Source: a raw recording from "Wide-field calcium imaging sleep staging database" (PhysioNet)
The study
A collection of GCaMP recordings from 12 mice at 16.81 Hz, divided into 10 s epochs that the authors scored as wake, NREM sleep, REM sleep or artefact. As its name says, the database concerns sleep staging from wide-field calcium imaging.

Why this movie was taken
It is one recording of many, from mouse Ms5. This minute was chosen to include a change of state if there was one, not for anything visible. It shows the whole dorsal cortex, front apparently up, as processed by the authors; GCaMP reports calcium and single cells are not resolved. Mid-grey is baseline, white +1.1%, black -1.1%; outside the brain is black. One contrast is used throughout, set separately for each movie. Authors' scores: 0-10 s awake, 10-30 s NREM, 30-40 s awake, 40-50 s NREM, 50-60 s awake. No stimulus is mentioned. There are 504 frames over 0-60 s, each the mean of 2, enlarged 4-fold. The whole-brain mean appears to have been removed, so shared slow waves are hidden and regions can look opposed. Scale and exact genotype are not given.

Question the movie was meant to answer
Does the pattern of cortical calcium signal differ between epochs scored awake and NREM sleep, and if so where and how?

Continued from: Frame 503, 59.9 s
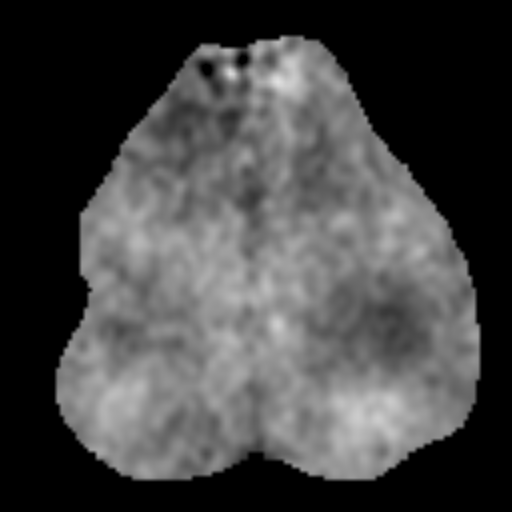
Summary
The dorsal cortex works as coupled areas in two hemispheres. Corticocortical, callosal and thalamic links probably group their activity, while arousal systems set how synchronous they become. GCaMP showed which areas rose or fell relative to the removed mean. In the first awake epoch, sensorimotor and visual areas traded the lead within fractions of a second. Near the first NREM score, paired motor highs (peak 11.1 s) reversed to front-low, back-high (13.4-13.6 s). At 17.3-18.1 s a high passed from medial to visual cortex, followed by a low from frontolateral cortex. Lateral somatosensory cortex then sank slowly and stayed low to 24.6 s. Paired frontal bursts at 23.3-24.2 s gave way to repeated front-back opposition from 25.1 s, strongest near 27.5 s. Motor cortex rose as awake scoring began (30.7 s), but frontal lows returned about once a second at 35.3-37.5 s. In NREM, frontal cortex swung by over 1% at 44.9-45.3 s over a long limb low. Medial, then frontal leads dominated the final awake epoch until an uneven front-low pattern at 58.8-59.9 s.

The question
The movie answers this partly: the states differ on balance but overlap moment to moment. Visual cortex exceeded frontolateral motor cortex by more than 0.5% for 33% of NREM-scored time (29-39% of each epoch) and 13% of awake time (11-15%). On average limb and motor cortex sat lower in NREM. Only NREM epochs exceeded 1%. Spatial contrast was also larger in NREM (0.28-0.32% against 0.25-0.26%). Still, front-low, back-high patterns occurred in awake scoring (0.8, 35.3-37.5, 59.0 s), and the largest frontal high came after the first NREM score, so single patterns do not identify state. In a second minute from this mouse the same opposition took from 0% to 43% of NREM epochs and 2% of its one awake epoch, and the awake epoch had the highest contrast. The bias may therefore be local to this minute. Shared slow waves, perhaps the strongest difference, are hidden by mean removal, and 10 s scores may miss drowsiness.

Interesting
1. The low passed from frontolateral to medial motor and then limb-parietal cortex near 18 s, with a similar order at 27.5-28.8 s. This could be a recurring slow-wave route, as in anaesthetised mice, where front-to-back waves predominate [PMC10011502], or staggered local events. Confidence is moderate for the order, low for travel. Test: map onset delays across many events without mean removal, alongside electrical recordings.

2. Frontal lows recurred about once a second at 35.3-37.5 s in awake scoring, as they did in NREM. Drowsiness, local sleep or scoring too coarse for brief lapses could explain this. Confidence is high for the recurrence, low for cause. Test: electrical recording of silent periods, with pupil and face video.

3. Slow drifts lasting several seconds, such as the lateral low (18-25 s) and limb low (43-49 s), partly followed the brightness of a curved vessel. Across this minute the correlation was about 0.6 for whisker cortex and -0.7 for limb cortex, but it did not recur in two other recordings of this mouse. Blood may contribute, or vessels may follow real activity; in NREM, bilateral slow swings in cortical blood volume grow markedly [PMC7758068]. Confidence is low. Test: compare the uncorrected signal with reflectance and calcium-insensitive fluorescence.

